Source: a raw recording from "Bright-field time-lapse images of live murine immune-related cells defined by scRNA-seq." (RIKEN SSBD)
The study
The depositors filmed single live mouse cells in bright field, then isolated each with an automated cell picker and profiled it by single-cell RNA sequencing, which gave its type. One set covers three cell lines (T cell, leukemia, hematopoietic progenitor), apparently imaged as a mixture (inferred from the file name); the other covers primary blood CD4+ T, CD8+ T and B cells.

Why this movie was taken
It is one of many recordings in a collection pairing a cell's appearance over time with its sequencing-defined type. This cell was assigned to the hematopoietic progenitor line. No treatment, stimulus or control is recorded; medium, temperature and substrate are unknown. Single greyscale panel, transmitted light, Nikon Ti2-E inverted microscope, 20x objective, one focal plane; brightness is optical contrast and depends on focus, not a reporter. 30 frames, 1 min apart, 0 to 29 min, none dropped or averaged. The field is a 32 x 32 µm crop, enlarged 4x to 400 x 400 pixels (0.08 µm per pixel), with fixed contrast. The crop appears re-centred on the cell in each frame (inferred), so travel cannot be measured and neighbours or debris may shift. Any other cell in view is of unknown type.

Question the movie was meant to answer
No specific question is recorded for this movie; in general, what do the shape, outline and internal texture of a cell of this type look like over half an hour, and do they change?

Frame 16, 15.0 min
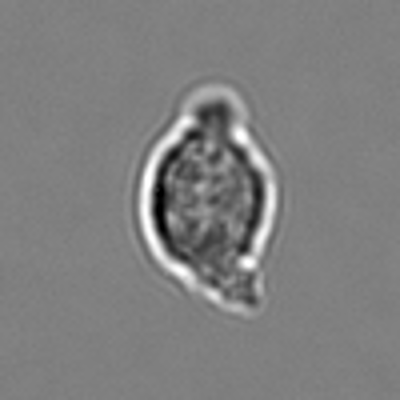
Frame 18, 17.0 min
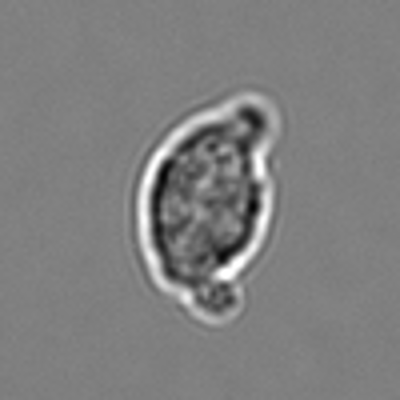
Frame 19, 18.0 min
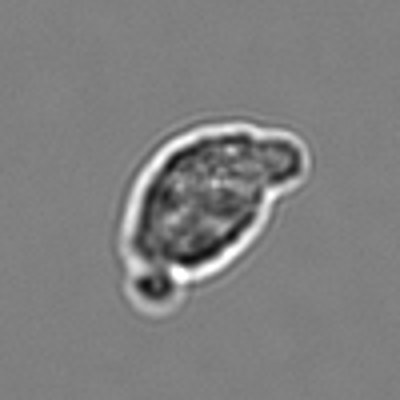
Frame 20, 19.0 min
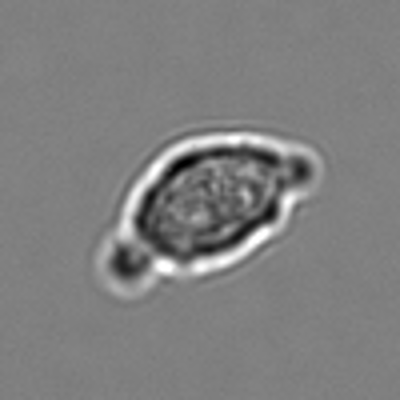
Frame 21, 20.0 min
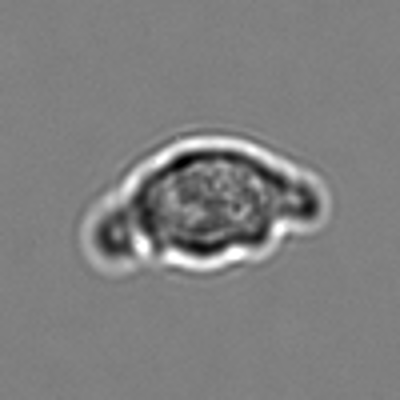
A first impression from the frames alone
A coordinated change of state at about 14-19 min: the outline smooths, the process beads up, the cell swings round, then lengthens. Seen: at 12-14 min the body is angular and the process is a crisp, granular, low-contrast foot. By 15-16 min the body is a smooth oval. At 18-19 min the process becomes a dark knob with a broad soft halo, the axis swings roughly 115° between 16 and 21 min, and length then rises to its maximum at 23 min. From 19 min on, both ends are often dark, soft-edged knobs beside a sharp body. The notes treat these as separate minute-scale events. Inference: the crisp process may be a foot close to the substrate, and its lift-off or contraction may free the cell to turn. Weak point: fast turns at 5 and 11 min occurred while the process was still textured.

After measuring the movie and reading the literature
A blood progenitor crawls, swings, then stops
In one filmed mouse blood-progenitor cell, faster sideways crawling came first, then the outline smoothed, the body swung about 110 degrees, the process turned into a dark knob, and the cell stopped; the cause was not tested.

The cell is a mouse hematopoietic progenitor with a process at one end and a blunt protrusion at the other. The first reader saw smoothing, beading of the process, a turn and lengthening at 14-19 min, and suggested that lift-off of an attached foot freed the cell.

What cannot be tested comes first: the file has no contact image, z-stack or marker, and no second cell in view at the key time. Cause and knob identity stay open, and everything below is one sequence in one cell (0 of 5 other movies, mostly round cells).

The described changes are largely real. My first outline measure missed the smoothing, but it failed its control; a better one, which detects added bumps, finds a step at 15 min. The process becomes a dark knob at 18 min, with no overlap with measured earlier frames, though a sharpness measure shows no step. The axis turns about 113 degrees, and length peaks at 23 min, partly as a longer trend. Body texture and background do not change, so a focus step is unlikely but not excluded.

A weak fixed background pattern lets the crop's travel be recovered. Cropping alone cannot have produced the shape, turn or knob, but stage error is not removed from the travel. The cell moved at about 1.1 um/min, then 2.7 from 13 to 22 min, then 0.6.

The order is faster sideways travel, smoothing, turn, beading, then a long parked cell. Visible beading does not precede movement or turning, and an earlier 93 degree turn happened without it. Lift-off is therefore not supported as the cause, though an unseen peel could fit.

From 15 to 21 min the process end shifted 2.1 um net (0.8-3.7 over six settings) and the far end about 30. This is not proof of an anchor: its path was 17.3 um, and a one-minute window shift takes the chance level from 0.5% to 10%. Nor was the process simply the rear: the cell first moved partly toward it, in 5 of 9 steps, and only then with the other end ahead, in 3 of 9.

I read this as ordinary amoeboid crawling with re-orientation, the process rounding into a possibly uropod-like knob. Uropods in human progenitors are in print (PMC2794375), as are spontaneous polarisation in leukemia cells and stationary feet in amoebae. What is left as new is only the minute-scale order in one unlabelled cell. Contact imaging with z-stacks and a wider field would decide it.

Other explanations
R1 Process as temporary pivot or sliding tether (about 15%). For: net shift small under all six settings; process end slower in 5 of 6 steps; random travel direction gives this in 0.5%. Against: for 16-21 min 10%, for 1-7 and 2-8 min 13% and 18%; for 14-20 the process shift is 4.4-5.3 um; windows chosen after looking; process path 17.3 um.
R2 Lift-off frees the cell (about 7%). Wrong order, and a turn without beading. One-minute sampling and no contact image: an unseen peel before 16 min, when the outline smooths, is not excluded.
R3 Passive drift, flow or stage error (about 8%). For: constant travel direction in 9 of 9 steps; whole-pixel shifts (subpixel SD 0.07-0.09) mean stage error may not be removed; two other progenitors travel 5-6 um/min median. Against: active shape change; neighbour moved the opposite way in y at 2-10 min, though it is out of view at 13-22; parked steps 0.1-0.8 um at 22-26 min, but one step is 1.6 at 26-27.
R4 Focus change (about 5%). Against: body texture and background unchanged. No second cell is in view at 17-19 min, so the proposed refuting test cannot be run.

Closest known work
Nearest: PMC2794375 (passages read): cultured human CD34+ progenitors polarise with a leading edge and uropod, with live imaging during migration. Same: front-rear shape in progenitors. Differs: human, markers, no turning or knob timing. Left as new: only the minute-scale order in one unlabelled mouse cell.
PMC7010256 (passages read): some cultured CLL cells polarise spontaneously and polarised cells migrate faster; HSPCs stated to need polarised shape to migrate. Differs: human CLL, population counts.
PMC3212573 (passages read): Dictyostelium walking, with pseudopods becoming stationary feet. Differs: amoeba, side feet, no end-around-end swing.
PMC8595366 (search opening only): repolarisation of neutrophil-like cells in channels; optogenetic, confined.
PMC3808352 (search opening only): neutrophil uropod retraction by filamin-A; knockout, chemotaxis.

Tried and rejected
Darker end is the slower end: rho 0.23-0.25, circular-shift p 0.27-0.33, rejected. First flank roughness metric: failed to separate visibly angular from smooth frames, replaced. Laplacian sharpness of the process: no step at 18 min. Long-lag travel fit: overlap lost, only lags 1-5 kept. Travel for plate6_10: no usable background. Knob pivot in plate2_53: in some windows the knob end moves less (0.6 vs 1.9 um RMS), in others both move alike; no comparable turn except an axis change at the end when the cell is nearly round. The whole movie's fastest 9-min block is 13-22 min, first of 29 circular shifts, but chosen after looking.

